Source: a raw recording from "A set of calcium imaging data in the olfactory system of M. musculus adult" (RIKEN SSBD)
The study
In vivo two-photon GCaMP imaging of sensory neuron cell bodies, their axon terminals in glomeruli, and mitral/tufted cells, comparing activity during nasal airflow and during odors at several dilutions.

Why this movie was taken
It is one of many recordings in this collection, not selected for its content. A living, tracheotomized adult mouse receives benzaldehyde 1:100 (odor and dilution inferred from the file label) for 12 s under artificial sniffing, one cycle per 0.6 s (inferred). GCaMP3 reports calcium in mitral/tufted cells, inferred to be dendrites in glomeruli. Both panels show the same 493 x 24 µm strip, 0.66 µm per pixel, enlarged 3x. Top: fluorescence in gray, fixed contrast, gamma 0.8, lightly smoothed. Bottom: dF/F against the mean of 48-53 s, 4 µm blur: black no change, red +30%, yellow +80%, white +150% or more, blue -25%, cyan -50%. 265 frames, 0.105 s apart, each the mean of 3 scans, cover 48.0-75.8 s of an 81 s recording. Stimulus times were not recorded; onset near 55 s is inferred from other trials' signals. No motion or bleaching correction; detector offset not subtracted, so dF/F values are approximate. No breathing trace.

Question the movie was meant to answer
Does calcium signal along the strip change around the odor exposure, and if so where, when, in which direction, and with any relation to the sniff cycle?

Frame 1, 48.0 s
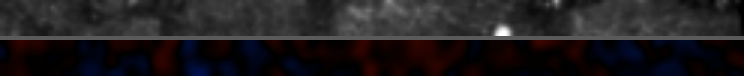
The strip probably crosses several glomeruli of the olfactory bulb, where mitral and tufted cells spread their apical dendritic tufts. In mice generally, each glomerulus collects axons from sensory neurons expressing one odorant receptor. Those axons release glutamate onto the tufts, while periglomerular and short-axon cells inhibit both the axon terminals and the tufts, so an odor can raise calcium in one glomerulus and lower it in another. GCaMP3 reports calcium entering the dendrites during synaptic input and spiking. Because sensory neurons can also respond to the mechanical force of airflow, artificial sniffing alone may keep this circuit rhythmically active. Benzaldehyde will test which tufts are excited or suppressed on top of that drive.

For now the tufts are at their pre-odor level: broad areas of diffuse, finely textured GCaMP3 fluorescence, plausibly glomerular neuropil, are separated by dimmer gaps, and dF/F shows only weak, scattered rises and dips. One frame cannot separate ongoing airflow-driven activity from detection noise. The single very bright, compact spot is perhaps a strongly labelled cell body or an autofluorescent deposit; its brightness alone does not show high activity, since it barely departs from its own baseline.

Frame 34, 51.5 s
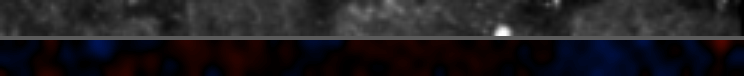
The mitral/tufted tufts are already rhythmically active before any odor response, apparently paced by the artificial sniff. The central neuropil, around the brighter, streaky processes, rises and falls about every 0.6 s, from roughly -4 to -7% at its troughs to +2 to +5% at its peaks, with no change in its average. This matches the inferred sniff cycle. The neuropil nearer the end away from the compact bright spot follows the same rhythm about half as strongly. The broad neuropil beyond the bright spot beats more weakly still and in nearly the opposite phase, about 0.3 s away.

Airflow-driven activity of sensory neurons is known in roughly half of glomeruli (PMC13116878), and mechanical sensitivity is the likely drive here, although an odor trace in the carrier air could do the same. Tissue movement is an unlikely cause: shifts at the sniff rhythm stay below 0.1 µm, the bright spot does not pulse, and the territories beat in different phases. A convincing benzaldehyde response should exceed this rhythm.

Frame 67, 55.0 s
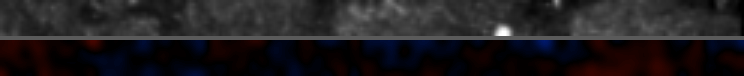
The mitral/tufted tufts keep following the sniff and still show no odor response. The central neuropil peaks every 0.6 s, at up to about +8% near 52.1 and 52.7 s, and drops to about -4% in between; averaged over each sniff it gains at most 2%. The broad neuropil beyond the compact bright spot beats in nearly the opposite phase, so when one territory is high the other tends to be low.

On top of its rhythm, the broad territory drifts up to about +5% from 53 to 54.8 s and is back near +2% by 55.0 s. This slow swell starts before the inferred odor onset, so it is probably spontaneous activity of that glomerulus, or of inputs to it, and not benzaldehyde.

Opposite phases could arise because the receptor neurons of different glomeruli fire at different times in the airflow cycle, or because inhibition in the bulb delays or inverts the weaker rhythm. The calcium signal cannot separate these.

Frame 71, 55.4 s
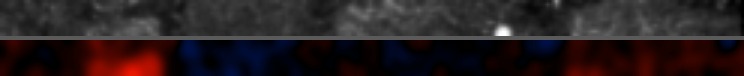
Mitral/tufted dendrites in one small territory, near the end of the strip away from the compact bright spot, abruptly gain calcium, possibly the first benzaldehyde response. They stay near baseline through 55.2 s, then reach about +20% on average, and +30% in places, one frame later, with the neuropil itself brightening. The rise stops sharply at the dim gap beside it, as expected if tufts of one glomerulus were driven together by shared sensory input and coupling. It is faster and stronger than the sniff rhythm, which this territory hardly shows, and fits the inferred onset, but a spontaneous burst is possible until it lasts or repeats.

The other territories still follow the sniff. The central tufts peaked near 55.1 s and are back at baseline, and the neuropil across the gap is in its usual trough, so its slight dip needs no lateral inhibition to explain it. The new rise begins about 0.2 s after the central peak, at a fixed point of the cycle if one inhalation carried the odor in. The neuropil beyond the bright spot, near +5%, is as yet within its earlier range.

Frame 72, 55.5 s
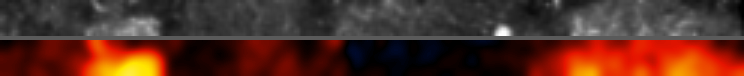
Benzaldehyde is now probably driving at least two separate groups of mitral/tufted tufts. The small territory that rose first climbs from about +30% to around +80% at its strongest in one frame, still bounded by the dim gap. The broad neuropil beyond the compact bright spot jumps from a weak rise to roughly +40 to +70%, far beyond its sniff rhythm. Its territory, over 100 µm wide with two stronger patches, could be one glomerulus or two adjoining ones.

Near-simultaneous rises in distant territories, with the central neuropil between them still at baseline and the bright spot almost unchanged, fit odor arriving in one inhalation and exciting receptor-specific inputs; a focus shift is unlikely. The lead of about 0.1 s could reflect stronger or earlier sensory input, though GCaMP3's rise blurs true latency. The neuropil across the gap, and that at the strip's end beyond the first territory, now stand near +10%, above their sniff rhythm, so weaker inputs may be joining.

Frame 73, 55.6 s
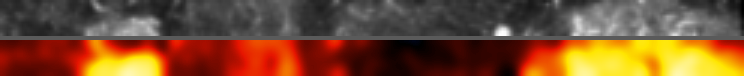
Benzaldehyde now appears to recruit a third group of mitral/tufted tufts while the first two keep gaining calcium. The neuropil across the dim gap from the first responder jumps from about +10% to +30 to +50% over roughly 50 µm, and its faint processes brighten too. Its rise, about 0.2 s after the first at half height, could mean weaker receptor input that takes longer to bring the tufts to threshold, or simply a smaller signal that is detected later. A slender process in the gap just beyond the compact bright spot also climbs to about +45%, probably a dendrite that shares input with one of the driven groups.

The first territory passes +100% in places, and the broad neuropil beyond the bright spot reaches about +80 to +100%, its two patches now nearly merged. The central neuropil stays within its sniff rhythm at about +7%, so the drive remains selective, while the neuropil at the strip's end gains about +16%. All these onsets fall within about a third of a sniff cycle, consistent with one inhalation carrying the odor in.

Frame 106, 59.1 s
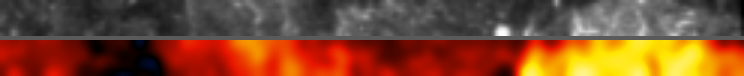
The mitral/tufted tufts, after a shared first peak, split into a transient response and sustained ones that follow every sniff. The first territory averages about +125% from 55.8 to 56.3 s, then falls smoothly to half by 57.4 s and is essentially back at baseline by 59.1 s, showing no clear sniff rhythm. Indicator decay alone cannot set this two-second fall, because the broad territory beyond the bright spot loses about 50% within 0.3 s in a single sniff. The drive therefore probably fades over several sniffs, through receptor adaptation or spike failure, presynaptic inhibition of the terminals, or periglomerular inhibition.

The broad territory starts near the display limit of +150%, then settles to a sniff average near +65% by 59 s, beating between about +55 and +85%. The third group beats between about +45 and +65% at its strongest. Its peaks come about a quarter of a second away from those of the broad territory, nearly opposite in the cycle. The central tufts joined within the first sniff and beat between about +15 and +35%, so they too receive drive. The process beyond the bright spot peaks near +117% at 56.4 s and slowly declines.

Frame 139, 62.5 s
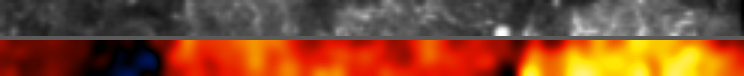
The mitral/tufted tufts repeat the odor response with each sniff, and their averages change little. The broad territory beyond the bright spot swings between about +35 and +80% every 0.6 s, its sniff average easing from about +65% to +53% and recovering to near +60%. The third group swings between about +40 and +65%, and the central tufts between about +20 and +35%, with sniff averages steady near +45% and +28%.

The phase of each territory is stable. The neuropil at the strip's end peaks first, the third group about 0.15 s later, the central tufts another 0.09 s later, and the broad territory about 0.26 s after the third group, almost opposite to it. Glomerulus-specific input timing could set this order, since sensory-driven glutamate input onto mitral/tufted cells already differs in its time course (PMC8578712), and inhibition could sharpen it.

The first territory does not recover: it averages about 0 to -2%, with small patches a little lower. Its tufts receive too little drive to follow the sniff while their neighbours continue. The process beyond the bright spot keeps declining, from about +90% to +67%, probably by adaptation.

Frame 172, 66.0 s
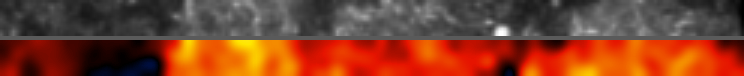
Benzaldehyde keeps driving the mitral/tufted tufts sniff by sniff, and no group takes the lead from another. The broad territory beyond the bright spot swings between about +40 and +84% in every cycle, with a sniff average steady near +60%. The third group swings between about +30 and +57% at its strongest, averaging just above +40%. The central tufts swing between about +22 and +36% around +28%. Because the broad territory peaks almost opposite to the third group, one is high whenever the other is low; these exchanges last half a sniff and are not slow shifts of activity.

Opposite phases within one odor mean that each glomerulus reports the inhalation at its own time, which could help carry odor identity. Different receptor input timing or inhibition between glomeruli could produce it.

Slow changes are confined to the weaker responders. The process beyond the bright spot declines from about +67% to +38%, and the neuropil at the strip's end from +17% to +14%, as adaptation would give. The first territory averages about -4%, silent through continued odor; suppression, lost drive or bleaching could each explain so shallow a dip.

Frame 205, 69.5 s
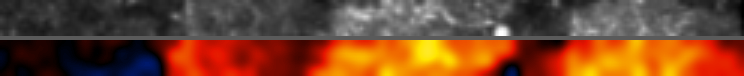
Benzaldehyde drive ends near 67.3 s, about 12 s after the first response, and the mitral/tufted tufts respond in different directions. The neuropil at the strip's end makes its last clear sniff peak at 66.9 s, the third group at 67.1 s, and then both lose most of their rhythm. The strip's end returns to within about 5% of baseline, and the part of the third group that was strongest falls from about +40% to +16%. The process beyond the bright spot drops to about +11%.

The broad territory gives one larger beat, to about +96% at 67.4 s, then falls to a sniff average near +45% and continues beating at less than half its odor amplitude. Airflow, residual odor or after-activity must still pace it.

The central tufts do the reverse. From about 66.9 s they climb over two seconds, from +28% to +58%, and their sniff rhythm all but disappears. This is an off-response, which is known but rare in glomeruli (2% of responding regions in PMC3578271). Release from inhibition or recovering sensory input could start it; the loss of rhythm suggests tonic activity no longer gated by each sniff. The first territory averages about -7%.

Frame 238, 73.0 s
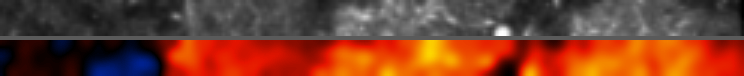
The mitral/tufted tufts stay active about 6 s after the inferred odor end, each territory in its own way. The central tufts fade smoothly from about +58% to +47% with almost no sniff rhythm, so their off-response is sustained and tonic. The broad territory beyond the bright spot holds a sniff average near +40%, still beating between about +30 and +48%, so it remains coupled to the airflow cycle, perhaps through lingering benzaldehyde or enhanced airflow drive.

The third group recovers after its drop. The part that was strongest during odor climbs from about +16% to +28%. Its edge beside the first territory swells to +50% or more in irregular waves 1.3 to 1.9 s apart, slower than one per sniff. That pattern suggests rebound or bursting of the local network more than odor still arriving with each inhalation.

The process beyond the bright spot, which had responded to the odor and then faded, recovers from about +11% to +41% and beats with the sniff again. Its rhythm, and tissue shifts of well under 1 µm, favor real dendritic activity over movement. The first territory stays about 6 to 8% below baseline on average.

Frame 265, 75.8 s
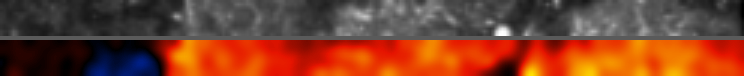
Mitral/tufted activity in this movie ends without returning to its pre-odor state, about 9 s after the inferred odor end. The central tufts keep fading, from about +47% to +40%, and remain without a clear sniff rhythm, although before odor they were the most rhythmic group. Their sustained after-activity has replaced the airflow rhythm, or airflow input has been weakened.

The broad territory beyond the bright spot still beats with the sniff between about +30 and +50%; its average stays near +40%, with at most a slight sag near 74.7 s. The third group continues to build, to about +55% along its edge beside the first territory and +37% elsewhere, in processes around dark, rounded gaps that may be unlabelled cell bodies. The process beyond the bright spot holds near +45%, also beating with the sniff. Lingering odor, rebound from adaptation or slow network activity could support these.

The neuropil at the strip's end is back near baseline, so the persistence is selective. The first territory averages about 8 to 9% below baseline, about -15% in its darkest patches, and its slow, steady descent could be lasting suppression or bleaching. Tissue shifts here are only a fraction of a micrometer, too small to explain the plateaus.

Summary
Mitral and tufted cells receive odor input in glomeruli, where sensory axons excite their dendritic tufts and local interneurons inhibit both. Before odor (48.0-55.2 s), calcium already followed the 0.6 s sniff, most strongly in the central tufts (about 9% peak to trough), with the broad territory beyond the bright spot in nearly the opposite phase. At 55.4 s the first small territory switched on, followed within about 0.2 s by the broad territory and a third group across the dim gap, probably as benzaldehyde arrived in one inhalation.

The first territory averaged about +125% near 56 s, yet was back at baseline by 59 s and drifted slightly below. The other groups then responded to every sniff: the broad territory swung between about +40 and +80%, the third group between +30 and +65%, and the central tufts between +20 and +35%, each at its own fixed phase. Near 67.3 s, about 12 s after onset, the odor drive ended. The strip's end and the third group fell, while the central tufts climbed to about +58% and lost their rhythm. At 75.8 s they were fading, and the third and broad groups were still raised, the broad one still beating with the sniff. Receptor-specific drive and timing, combined with adaptation and inhibition, probably produced these different time courses.

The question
The movie answers most of the question. Calcium clearly changes around the inferred odor exposure: up from 55.4 s in most of the strip, strongly in the broad and first territories, moderately in the third group and weakly in the central tufts. The only lasting decrease is shallow, 8 to 9% on average in the first territory at the end, and bleaching could contribute. Changes near 67.3 s, down in some territories and up in the central tufts, mark an offset that fits the 12 s exposure.

The signal is related to the sniff cycle. It oscillates with a period of 0.60 s before, during and, in the broad territory, after odor. During odor the broad territory peaks about 0.26 s after the third group, nearly opposite in the cycle, and the central tufts lie between them. Sniff-linked tissue motion is below 0.1 µm and the bright spot does not pulse appreciably, so movement is not the cause. Three other benzaldehyde trials of the same strip show the same phases, transient and off-response. Without a breathing trace the phases cannot be assigned to inhalation or exhalation, and without a blank trial odor cannot be fully separated from other events tied to its delivery.

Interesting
1. The first territory responds earliest, stops within about 3 s and never follows the sniff, while its neighbours do so for 12 s. Its receptor neurons may adapt or stop spiking under strong drive, or inhibition may silence the tufts. The transient is certain; that it is followed by active suppression is only weakly supported. Lower dilutions, imaging of the sensory terminals and local GABA receptor block would separate these.

2. The central tufts are the most sniff-locked before odor, but after odor they carry the highest calcium with almost no rhythm (about 2% peak to trough). This off-response appears in all four trials. Release from inhibition may leave the tufts tonically active, or airflow input may be weakened. Confidence in the event is high, in the cause low. Varied pulse lengths, and imaging of sensory terminals and tufts in the same glomerulus, would test it.

3. Territories keep stable and partly opposite phases within one sniff, before odor and during it. Glomeruli may encode odor and airflow by timing, set by their receptor input or by inhibition. Confidence in the phases is high. A pressure-triggered recording with varied airflow speed and odor concentration, in terminals and tufts, would show where the timing arises.

